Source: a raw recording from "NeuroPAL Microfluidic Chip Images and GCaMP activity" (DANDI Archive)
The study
The authors image calcium across head neurons of young adult C. elegans held in a microfluidic chip while a salt and two odours are presented in turn. The NeuroPAL colour code identifies neurons in a separate still image, not shown here.

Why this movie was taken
It is one worm (20190928_13, strain OH16230) of many, collected to study how identified neurons represent chemical stimuli; it was not chosen for what it shows. Nuclear GCaMP6s is in all neurons: round spots are nuclei, brighter when calcium rises. Fine specks behind the brain are probably autofluorescent gut granules. Pulses: 160 mM NaCl 19.8-29.8 s, 2,3-pentanedione 79.8-89.8 s, 2-butanone 139.8-149.8 s. One grey panel, 0-179.2 s, 240 frames about 0.75 s apart, each averaging 3 spinning-disk volumes (4 per second). Maximum projection of 21 planes 1.5 µm apart, so nuclei at different depths can overlap; enlarged 2x; 0.267 µm per pixel. Contrast is fixed, gamma 0.7; motion and bleaching are uncorrected. The picture may be rotated or mirrored. No neuron names or stimulus marks are shown.

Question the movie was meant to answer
Do any head nuclei change in brightness during or after each pulse, which ones, and do the stimuli differ?

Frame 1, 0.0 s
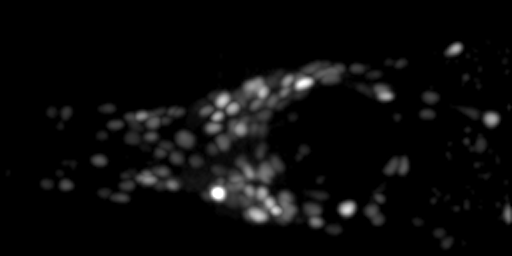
The worm's head nervous system awaits its first stimulus, its roughly 200 neurons packed into ganglia around the pharynx. The nose probably lies at the tapering end: small clusters fitting the anterior ganglion come first, then a sparser zone where the nerve ring likely runs, then two dense ganglia flanking a dark, nucleus-free oval that is probably the pharyngeal terminal bulb. Specks resembling gut granules at the other end support this orientation.

Sensory endings at the nose sample the fluid. Their voltage changes, mostly graded, open calcium channels, and nuclear GCaMP6s follows the calcium with some lag. Interneurons in the ring integrate these inputs, and motor neurons drive the muscles. From other work, ASEL responds to rising salt and ASER to falling salt (PMC6333676). AWC is inhibited by attractive odours and rebounds on removal; of the two AWCs, only AWC-ON senses butanone and only AWC-OFF senses pentanedione (PMC2213652). The three pulses will therefore test both onset and offset responses.

Nearly 20 s before salt, most nuclei are dim to moderate, but one just behind the presumed ring and one along the bulb's opposite flank reach the display ceiling, and a few others are bright. These cells may be spontaneously active or simply express more sensor; one frame cannot separate the two, and saturation would hide further rises in the brightest.

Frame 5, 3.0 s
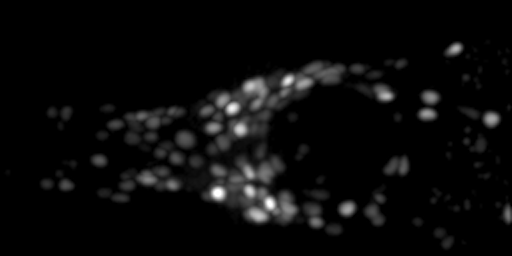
The head network is switching activity on its own: within 3 s, well before salt, one set of neurons loses calcium while another gains it. In the ganglia behind the presumed ring, a nucleus along one bulb flank loses about half its signal and two closer to the ring fade steadily, while their immediate neighbours brighten. The opposite ganglion has the same mix, partly in mirror-placed cells, so the two ganglia are probably the left and right sides of the head seen from above or below. A pair behind the presumed bulb rises together from dim to bright. Nuclei keep their positions, so movement or a focus shift is unlikely to explain opposite changes side by side.

The network is therefore active without a stimulus, and some bright cells owe their brightness to calcium. In other recordings, head activity switches between neurons driving forward, backward and turning movement (PMC13661047), so a motor-state switch is a reasonable guess. Imaging had already run for about 40 s before this clip, so the light coming on is an unlikely trigger. Later changes must outlast this background to count as stimulus responses.

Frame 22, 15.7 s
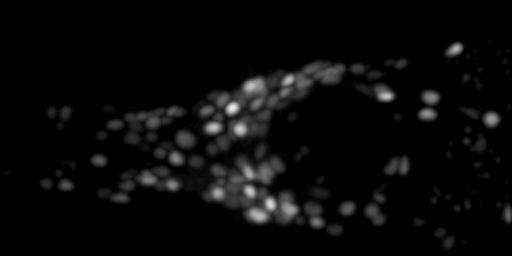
The head network completes the switch that was under way at 3.0 s and settles before salt arrives, through slow drifts rather than another abrupt change. The nucleus just behind the presumed ring that saturated at 3.0 s loses calcium smoothly, steeply until about 9 s and more slowly afterward, ending at about half the display ceiling. Other cells that were bright at 0.0 s drain with it, including the one along the opposite bulb flank and one beside the bulb. A nucleus in the opposite ganglion brightens until about 12 s and then levels off, and one near the ring in the anterior ganglion roughly doubles. The pair behind the bulb peaks at about 4.5-6 s and then eases by more than a quarter.

Many other nuclei hold nearly steady, so bleaching alone cannot explain the large losses. The smooth decay suggests that calcium entry fell and pumps are clearing the remainder, with GCaMP6s and nuclear exchange slowing the readout. The end of a spontaneous active state would fit; adaptation to the imaging light is less likely, as that had been on for some 40 s before the clip. These cells enter the salt pulse on moving baselines, so a continued drift there should not be read as a response.

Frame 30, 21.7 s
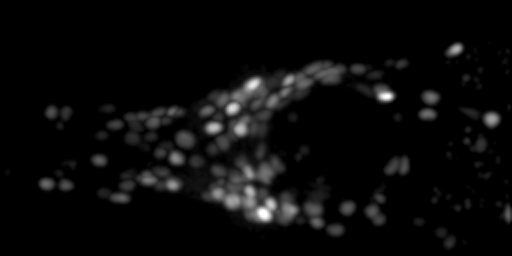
Salt has probably reached the nose, and a select set of neurons on both sides of the head is answering. Until 19.5 s the network barely changes. By 21.0 s, about a second after the pulse begins, two nuclei in one ganglion behind the presumed ring and one in the opposite ganglion start to rise. By 21.7 s one of them is saturated, and a nucleus at its mirror position near the opposite ganglion's outer edge is bright too. One cell on each side near the nose brightens three- to fourfold between these last two readings. An outer-edge neighbour of the saturated cell dims over the same second, so some neurons are probably being inhibited while others are excited. Most other neighbours hold steady, so a focus shift or whole-head movement is unlikely.

This abrupt, shared timing contrasts with the earlier drifts. ASEL responds to rising salt but lies on one side only, so the two-sided pattern probably includes other salt- or osmotically sensitive pairs, or downstream recruitment; identities are unknown. A pressure change at the valve switch, or a coincident spontaneous state change, could also contribute.

The nucleus beside the presumed bulb is a useful exception: it was already brightening by 18.0-18.7 s, so its rise cannot have been started by salt.

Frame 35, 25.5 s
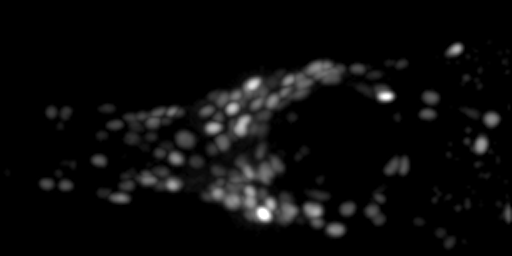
While salt is presumably still at the nose, activity is spreading from the first responders to other cells, and the earliest responses already differ in duration. The saturated nucleus in the ganglion behind the presumed ring stays at the display ceiling, so its calcium remains high. The two nose-end cells that brightened at 21.7 s are fading again by 23.2 s, fitting a brief onset or valve-pressure response.

Further back along the same ganglion, one nucleus brightens from 22.5 s and is still climbing at 25.5 s. A second, beyond it, climbs more gradually. In the opposite ganglion, an elongated nucleus rises by 23.2 s, while a cell far behind the bulb goes from dim to bright at about 24-25 s. At the same time inner cells on both sides that were bright before salt lose about a fifth of their signal, so the pulse also dampens the state it arrived in. Staggered onsets suggest downstream recruitment, perhaps a motor-state change, though slower sensor kinetics or spontaneous activity could also contribute.

Faint nuclei at the bulb's edge blur at 21.7 and 24.0 s and then recover, probably from pharyngeal movement rather than calcium.

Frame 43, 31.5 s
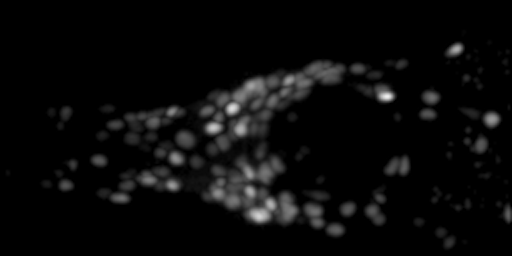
As salt leaves, off-responses appear beside a fading on-response. The ganglion nucleus that saturated at salt onset starts losing calcium by about 28 s, while salt should still be present, suggesting adaptation. It drops further after the pulse ends at 29.8 s. By 30.7 s an overlapping outer-edge neighbour has brightened, shifting the brightest spot sideways, and a nucleus at the mirror position in the opposite ganglion rises with it. Both had lost close to half their signal during the pulse, so they behave as a left-right pair that salt suppresses and its removal releases. AWC is a candidate, since it is held down by attractive stimuli and may be recruited to salt by ASE (PMC8429449); ASER alone would give a one-sided off-response. NeuroPAL colours are needed to test it.

In the opposite ganglion, the outer-edge onset responder fades from about 25 s, well before salt ends. Near the nose, two cells drop and another rises around salt removal. These opposite changes argue against a simple focus shift, but a valve-pressure effect remains possible.

Several later-recruited cells, including the one far behind the bulb, also decline, some before salt ends, so their activity does not simply track salt. Most other nuclei hold steady.

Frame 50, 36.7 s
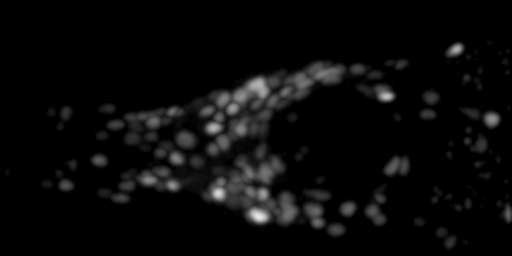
After salt removal, the head network is moving into a different activity pattern, with one set of cells losing calcium as another gains it. In one ganglion behind the presumed ring, a bright inner nucleus fades smoothly throughout, as does a neighbour nearer the bulb, while cells at that ganglion's outer edge brighten from about 33 s. In the opposite ganglion, an elongated nucleus and two others dim. Near them, a cell at the bulb-facing side rises by 34.5-35.2 s, and one nearest the ring climbs slowly and then sharply by 36.7 s. Nuclei at the mirror positions of these two also start up, so the new pattern recruits both sides. That ganglion's bright outer-edge spot stays high.

These late rises come 5-7 s after the pulse, so they more likely reflect interneuron or motor-state switching than direct sensing of salt removal, though a spontaneous switch like that at 3.0 s remains possible. The pair behind the bulb that rose at 3.0 s dims by about half, and the bright cell beside the bulb dims too. A second, closely apposed pair at the bulb's far end holds steady, arguing against general bleaching.

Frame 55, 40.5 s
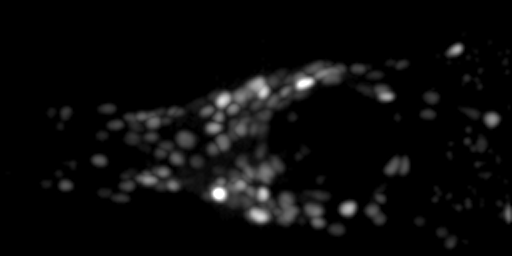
The switch that began after salt removal is now deepening into a coordinated active state, with widely separated neurons on both sides of the head gaining calcium within about 3 s of each other. The cell nearest the ring that was already climbing at 36.7 s leads, reaching the display ceiling by about 38.2 s and staying there. In the opposite ganglion, a nucleus well back along the bulb's flank brightens from about 38 s and is near saturation by 39.7 s. The cell at the leader's mirror position, closer to the ring, triples by 40.5 s, and another mirror-placed pair, one cell in each ganglion, doubles or more. A nucleus beside the bulb, behind the leader's ganglion, climbs from about 37.5 s. The sharing of this rise between left and right partners fits a bilateral command circuit.

Meanwhile two inner nuclei of the opposite ganglion and the bright cell beyond the bulb keep fading. Their neighbours hold position, so movement explains little.

Eight to ten seconds after salt left, such opposed, shared changes fit a motor-command switch, perhaps toward reversal, better than direct salt sensing. Salt removal may have triggered it, but one trial cannot exclude spontaneous timing.

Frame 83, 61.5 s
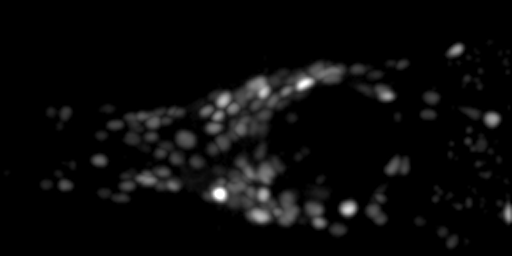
The active state that formed after salt removal has become a long plateau, with its main cells holding calcium for some 20 s with no stimulus present. The leader nearest the ring stays at the display ceiling, which could hide a slow decline; its mirror partner eases by about a quarter. The nucleus along the opposite bulb flank remains near saturation, and the one beside the bulb gains a little more by about 47 s and then holds. Such persistence probably reflects sustained depolarisation within a recurrent circuit and fits a prolonged motor-command state, although the leader could instead have a slow salt-off response.

Elsewhere calcium is draining away. A small inner nucleus in the leader's ganglion fades smoothly until about 55 s, the outer-edge pair that rebounded after salt dims more modestly, and an anterior-ganglion nucleus peaks near 46-48 s before falling. Stable neighbours argue against bleaching alone.

Between 60 and 61.5 s, a small ring-side nucleus in the opposite ganglion brightens. This is about 18 s before pentanedione, so it is probably spontaneous.

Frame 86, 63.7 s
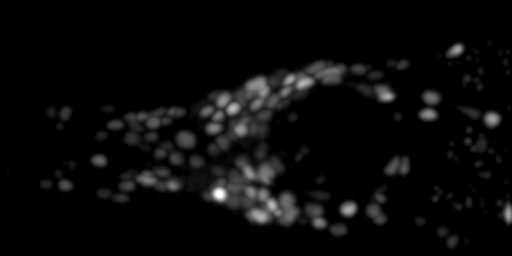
The long plateau is breaking up, and the network is flipping into an opposing state about 16 s before pentanedione. The near-saturated nucleus along the bulb flank starts losing calcium by 62.2 s and is only moderately bright by 63.7 s. The nucleus beside the bulb and the leader's mirror partner fall with it, as do several cells in both ganglia behind the ring. Over the same 2 s, calcium climbs in their close neighbours, in inner nuclei on both sides, and in a pair of cells beyond the bulb.

The small ring-side nucleus that was rising at 61.5 s peaks at 62.2 s and is already fading, a burst of a few seconds timed to the switch itself. A turn-related neuron that fires as a reversal ends would behave this way, but that is a guess.

Unmoved nuclei changing in opposite directions point to a circuit switch rather than movement. Mutual inhibition between command circuits would fit, perhaps a reversal-like state giving way to a forward-like one, but neuron identities are needed. With no stimulus present, the switch is probably spontaneous.

The leader stays at the display ceiling, so it may not belong to this state, though saturation could hide a decline.

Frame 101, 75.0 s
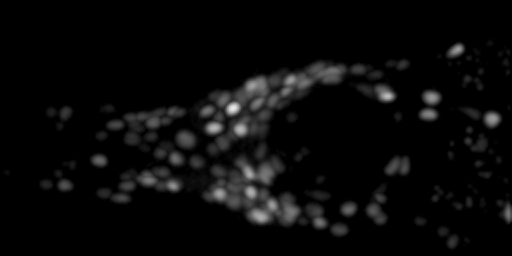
The network is completing its switch and settling into the opposing state, about 5 s before pentanedione. The leader nearest the ring finally loses calcium: it drops below the display ceiling by 66.0 s, then declines more slowly to moderate brightness by 75.0 s. The nucleus beside the bulb also keeps fading, as do two small cells near the ring and one further back in the opposite ganglion. This fast-then-slow decay suggests that calcium entry fell and clearance is finishing, with sensor lag.

In the opposite ganglion, one nucleus climbs close to the ceiling by about 67.5 s and holds, while a neighbour nearer the ring rises gradually through 75.0 s. An inner nucleus of the leader's ganglion brightens and stays up. Sustained, opposed levels fit a stable command state, perhaps forward-like. The bright cell beside the bulb, on the flank nucleus's side, gains calcium from about 73 s, with no stimulus present.

The leader's fall so soon after the switch weakens my suggestion that it stood apart; saturation probably hid its earlier decline, though a slow salt-off response ending by coincidence remains possible.

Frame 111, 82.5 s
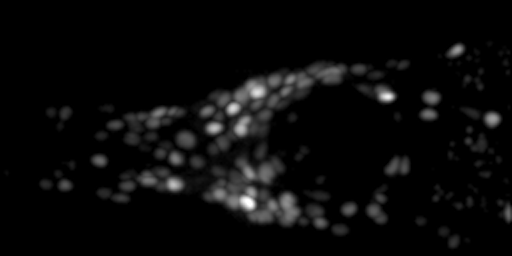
Pentanedione has probably reached the nose, and a small set of neurons answers abruptly on both sides of the head. The network is nearly steady until 80.2 s. By 81.0 s, about a second after the pulse begins, one nucleus in a ganglion behind the presumed ring gains calcium, and it saturates by 81.7 s. By 82.5 s a nucleus at its mirror position near the opposite ganglion's outer edge, an inner cell there, one cell on each side of the anterior ganglion and a mirror-placed pair further back have also brightened.

Nuclei keep their places, so they can be matched to the salt pulse. The leading responder and the inner cell also answered salt, but the nucleus that saturated in salt does not rise now, and the brief nose-end pair stays flat, so a shared valve jolt cannot explain either. AWA, an odour-sensing neuron in other work, is a candidate for the strongest pair.

The outer-edge cell that rebounded after salt halves its signal within about 2 s, as expected if it is AWC-OFF, the AWC that senses pentanedione (PMC2213652). Inner cells on both sides dim too, perhaps a shift in network state. The bright cell beside the bulb had been rising since about 73 s, too early for the odour to have started it.

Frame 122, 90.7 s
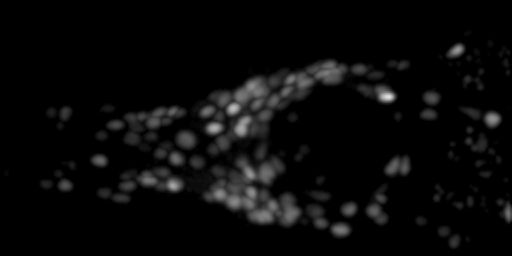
Pentanedione responses are splitting into a transient and a sustained class. The leading ganglion nucleus falls below the display ceiling by 84.0 s and fades toward its neighbours' level by 90.7 s. Its mirror partner at the opposite ganglion's outer edge decays alongside it, both having lost about half their rise by 85.5 s. Most of that loss comes before the odour ends at 89.8 s, so their calcium signals onset more than continued presence, probably through sensory adaptation or channel inactivation.

In contrast, the anterior-ganglion cell on each side and an inner cell behind the presumed ring stay elevated through 89.2 s, then all drop by 90.7 s. This match to the pulse makes a brief valve-pressure jolt an unlikely explanation for them, though a lasting flow change remains possible. The outer-edge cell that dimmed at odour onset mirrors them in reverse: it stays at less than half its earlier level for the whole pulse and begins to recover at 90.7 s, which fits a sensory neuron inhibited by the odour.

As the sustained cells fall, a dim nucleus along the bulb's flank brightens, probably an off-response or early downstream switching. The pair beyond the bulb fades slowly from before the pulse, apparently independent of odour removal.

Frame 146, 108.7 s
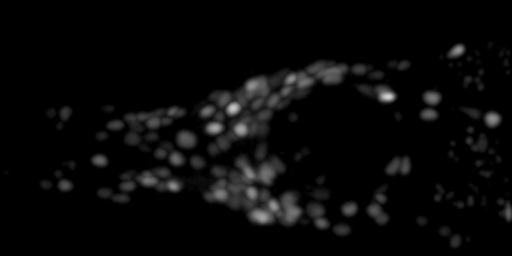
Pentanedione removal releases a suppressed sensory-like cell, and the network's earlier active state then recovers. In one ganglion behind the presumed ring, the outer-edge nucleus held down during the odour more than doubles by 91.5 s, within 2 s of odour offset, overshoots its pre-odour level at about 93.7 s, and settles back to that level by about 106 s. Its mirror-placed counterpart in the opposite ganglion shows no matching jump. In other work only AWC-OFF, one of the two AWCs, senses pentanedione (PMC2213652), so this one-sided release fits AWC-OFF well; identities are needed. A dim cell beside the bulb also rises, then returns toward baseline by 108.7 s.

A wider, slower change follows. Mirror-placed inner nuclei on both sides dip to their lowest at about 92-94 s and then roughly double by 97-98 s, and one of the pair beyond the bulb nearly triples by 99 s before draining again. These are cells of the state that preceded the odour, so the network had been pushed partly out of it and now returns. The leader's set stays quiet, so unlike after salt no opposing plateau forms, but one trial of each cannot make that difference stimulus-specific.

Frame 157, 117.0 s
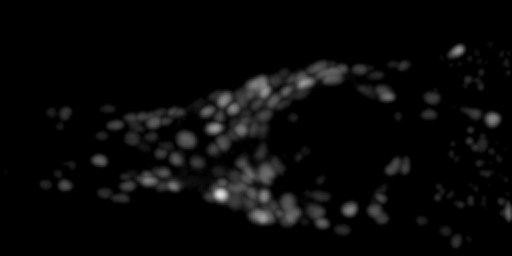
The head network is switching again, about 25 s after pentanedione left and 23 s before butanone, so this is probably spontaneous. The outgoing cells lose calcium first. Two bright inner nuclei of one ganglion behind the presumed ring, the bright cell beside the bulb and the pair beyond it fade smoothly from about 110 s, as do several nuclei in the opposite ganglion. That ganglion's nucleus nearest the ring, probably the post-salt leader, then climbs from about 114 s and is close to the display ceiling by 117.0 s. By then a close neighbour, a few cells across the ring-side and bulb flank of the other ganglion, and the nucleus beside the bulb behind the leader have also brightened.

This order and layout resemble the state that formed after salt, perhaps a reversal command returning as the opposing circuit's activity weakens and releases it from inhibition. Its return without salt weakens my idea of a slow salt-off response in the leader.

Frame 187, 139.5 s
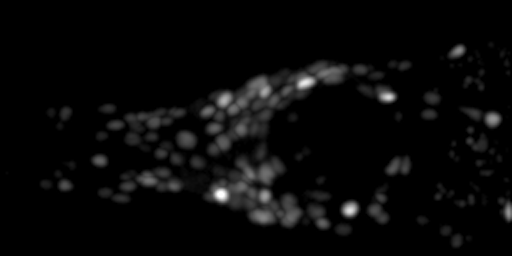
The spontaneously re-formed active state matures into a plateau of more than 15 s with no stimulus present, repeating the post-salt pattern. By 120.7 s the leader nearest the ring has reached the display ceiling, and the nucleus along the opposite bulb flank jumps from moderate to saturated. The nucleus beside the bulb behind the leader climbs until about 124.5 s, then holds. The flank nucleus slowly loses calcium from about 128 s, while the leader stays saturated, which would hide a similar loss. An inner ring-side nucleus keeps fading as a close neighbour gains a little. The recurrence strengthens the case for an intrinsic command state, probably reversal-like, that salt did not need to create.

Separately, the nucleus at the far end of the bulb, at the same place as the cell that rose before the earlier pulses, begins rising at about 134.5 s, triples by 137 s and holds, so butanone cannot have started it. Its three rises began near 17, 73 and 134 s, so an intrinsic rhythm of roughly 60 s is possible. Butanone will arrive during this ongoing state, which could mask or shape responses.

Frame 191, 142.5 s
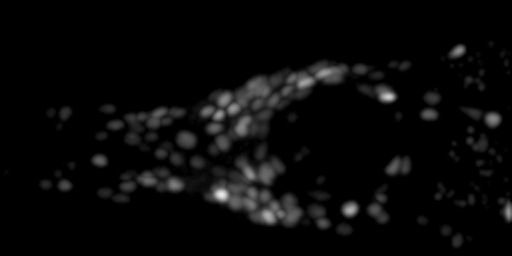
Butanone has probably reached the nose, and the reversal-like plateau is breaking up as another set of neurons activates. The small ring-side nucleus opposite the leader starts rising by 140.2 s, only about 0.4 s after the nominal onset, and is bright by 141.0 s. It is the same cell that burst at 62 s when the previous plateau collapsed with no stimulus, so it probably marks the end of the state rather than the odour. From 141.0 s the bulb-flank nucleus, a bright inner cell in the leader's ganglion and their mirror-placed partners lose calcium. The leader drops below the ceiling, and its partner beside the bulb dims, by 141.7-142.5 s.

The sensory-like onset set appears slightly later, at 141.7 s: the outer-edge cell in the leader's ganglion that led the salt response, the inner cell opposite, and the anterior-ganglion cell on each side, with one cell beyond the bulb following. The strongest pentanedione responder rises only a little. The collapse thus starts before most of these responses are visible. In other work, butanone inhibits AWC, which favours forward movement, so an odour-triggered switch would fit, but a spontaneous collapse coinciding with the pulse remains at least as possible.

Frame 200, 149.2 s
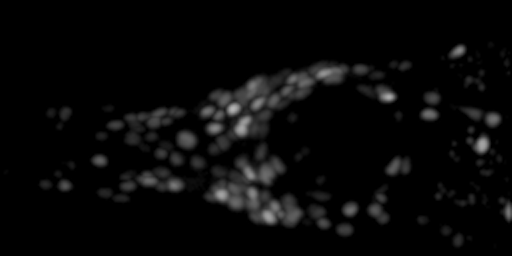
With butanone presumably still present, the reversal-like state is shutting down and a different activity pattern is taking over. The leader nearest the ring loses calcium quickly until about 145 s, then slowly, and its partner beside the bulb and the opposite bulb-flank nucleus also fade. Calcium entry has probably dropped, leaving clearance to finish. The ring-side nucleus that burst at the break-up eases to a plateau until about 148 s and then drops, while inner neighbours on both sides brighten and hold, so the transition activity was transient and the new state is not.

A cell far behind the bulb activates late: it begins rising by 144.0 s, is bright by 145.5 s, peaks near 147.0 s and then eases slightly. Neighbouring gut-like specks stay constant, arguing against a focus shift. It sits exactly where the far-posterior cell recruited during salt did, and its lag of about 4 s is the same, so it is almost certainly the same neuron. It stayed silent during pentanedione, so neither a pulse nor a flow change alone recruits it. The lag suggests downstream recruitment, perhaps by a motor state, rather than direct odour sensing.

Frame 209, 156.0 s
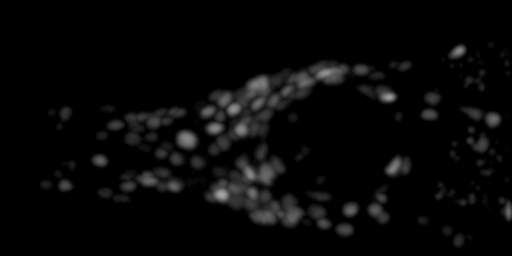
The network is answering butanone removal, with several onset-recruited cells losing calcium while others gain it. Within about 2 s of the pulse ending at 149.8 s, the outer-edge onset responder, the inner cell in the opposite ganglion and the anterior-ganglion cell on each side have dimmed. The inner and anterior cells dropped the same way when pentanedione left, so these neurons may track a stimulus being present, although flow changes with each pulse too.

By 151.5 s a large nucleus just in front of the presumed ring, which had been creeping up since about 146 s, and outer cells of the inner cell's ganglion have brightened, and they stay up for most of the interval. One outer cell had lost nearly half its signal during butanone and nearly doubles on release, from the opposite side to the cell that rebounded after pentanedione. In other work only AWC-ON senses butanone and only AWC-OFF senses pentanedione (PMC2213652), so the two would fit the AWC pair, though identity is unproven. In the outer-edge responder's ganglion, one nucleus brightens briefly around 153 s, perhaps a later downstream response.

The far-posterior cell drains steadily to 156.0 s, while one of the apposed pair at the bulb's far end rises gradually. Most other nuclei hold steady, arguing against a focus shift.

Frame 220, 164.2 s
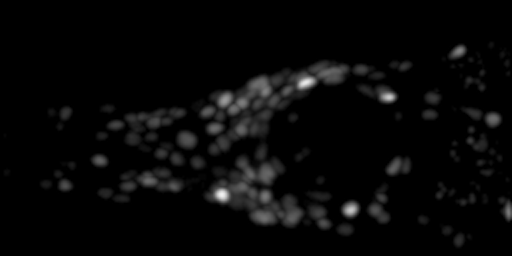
The reversal-like state is forming for a third time, with the familiar cells regaining calcium as the opposing set loses it. The leader nearest the ring is already climbing by 157.5 s and comes close to the display ceiling by the end of the interval. The opposite bulb-flank nucleus and the leader's partner beside the bulb follow from about 159 s and are bright by 161.2 s. The leader's mirror partner, on the ring side of the flank nucleus's ganglion, also rises, more modestly than before.

Meanwhile two inner cells of that ganglion, an elongated one in the leader's, and cells beyond the bulb fade, mostly before 161 s. The early losses fit a command circuit releasing its rival from inhibition. The bright cell at the far end of the bulb rises again from about 156 s to a new plateau by 160 s, only some 20 s after its last rise and with no pulse due, which weakens the idea that it keeps a 60 s rhythm.

The large nucleus in front of the ring also fades by 159 s, so its apparent off-response was temporary. The state begins about 8 s after butanone removal, much as it did after salt, so removal may bias the switch. Its spontaneous appearance near 117 s shows that removal is not required.

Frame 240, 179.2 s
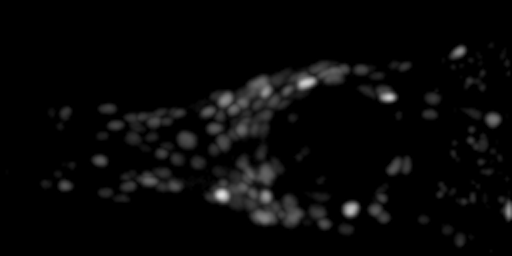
The re-formed reversal-like state holds as a third plateau through the end of the recording, about 29 s after butanone left, so its core cells again sustain calcium without a stimulus. This time the leader nearest the ring does not quite reach the display ceiling: it peaks near 166 s and then declines slowly, as the opposite bulb-flank nucleus does, while the leader's partner beside the bulb holds until about 175 s and eases slightly. These slow declines and the lower peaks probably reflect partial adaptation and some bleaching, since an inactive-looking nucleus behind the bulb has dimmed by about a third over the movie.

A mirror-placed pair, one cell deeper in the leader's ganglion and one ring-side in the flank nucleus's, gains calcium until about 166-168 s. Both hold, so they are followers of the state on both sides. An anterior-ganglion nucleus brightens separately between 177.0 and 179.2 s, probably spontaneously.

Overall, each pulse was followed by brightness changes in some nuclei, and matching positions shows that the sets differ between stimuli, but single trials over recurring state switches cannot settle which differences are stimulus-specific. That needs NeuroPAL identities and repeats.

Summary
Sensory neurons at the nose detect salt or odour. Interneurons integrate their signals with the network's own state and pass them to motor circuits. Nuclear GCaMP6s reports the resulting calcium with a lag. Many active nuclei come in mirror-placed pairs, so the two dense ganglia are probably left and right.

The dominant process was switching between two opposed activity patterns. In one, a ring-side "leader" nucleus, a partner beside the presumed bulb and an opposite flank nucleus were bright together, joined by the leader's mirror partner. This set was already bright at 0.0 s, so the recording probably began in that state. It ended over the next seconds, returned at about 37-40 s and collapsed around 62-66 s. It formed again at about 115-120 s, broke up from about 141 s as butanone arrived, and returned at 158-162 s, lasting to the end. Between episodes other cells dominated, including a pair beyond the bulb that is bright at 75.0 s. Reversal and forward command circuits are a likely but unproven interpretation.

Smaller, abrupt responses followed each pulse on this changing background.

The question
Largely answered for which nuclei changed, not for their identities. About 18, 12 and 17 nuclei brightened within 1-4 s of the salt, pentanedione and butanone onsets, against about 3 at times without a stimulus, although a spontaneous switch could reach 11 and the butanone count includes one.

Matched by position, the sets differ. A nose-end pair answered only salt, briefly. A pair near the outer edge of the ganglia answered salt strongly; one of them also answered butanone, and neither rose to pentanedione. Another ganglion pair answered pentanedione most. An inner cell and an anterior-ganglion cell on each side rose in all three pulses, most in pentanedione, and fell as it left. Two outer cells on opposite sides were suppressed and then released: both rebounded after salt, one after pentanedione, the other after butanone. Broad state changes followed salt removal and accompanied butanone onset; pentanedione only dented the ongoing state, which recovered by about 98 s. Each stimulus came once and states differed, so these contrasts may not be stimulus-specific. ASE, AWA and AWC remain candidates.

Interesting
1. The same set brightens repeatedly, with and without a stimulus (0.0, 139.5 and 179.2 s), and a small ring-side nucleus opposite the leader was bright as the state ended: fading at 0.0 s, and bursting at 62 and 141 s. This suggests a recurrent intrinsic state with its own termination signal, perhaps a turn neuron. I am confident of the recurrence, less of the motor meaning. Identify the cells, record without stimuli, and silence AVA or track behaviour.

2. The suppressed-and-released outer pair splits the odours as AWC-OFF (pentanedione) and AWC-ON (butanone) would (PMC2213652). My confidence is moderate, because neighbours overlap in projection and the state changed during butanone. Confirm with NeuroPAL colours and repeated pulses in shuffled order.

3. A cell far behind the bulb activated about 4 s after salt and butanone onset, at the same position and lag, but not in pentanedione. Delayed recruitment by a motor state or neuromodulation would fit. My confidence is high that it is one cell and low for the cause. Identify it, and test mutants defective in synaptic or neuropeptide release. By contrast, a bulb-side nucleus that rose before all three pulses (from about 17, 73 and 134 s) rose again at 156 s with no pulse due, and three other worms showed no comparable cell, so a cue or 60 s rhythm is unlikely.

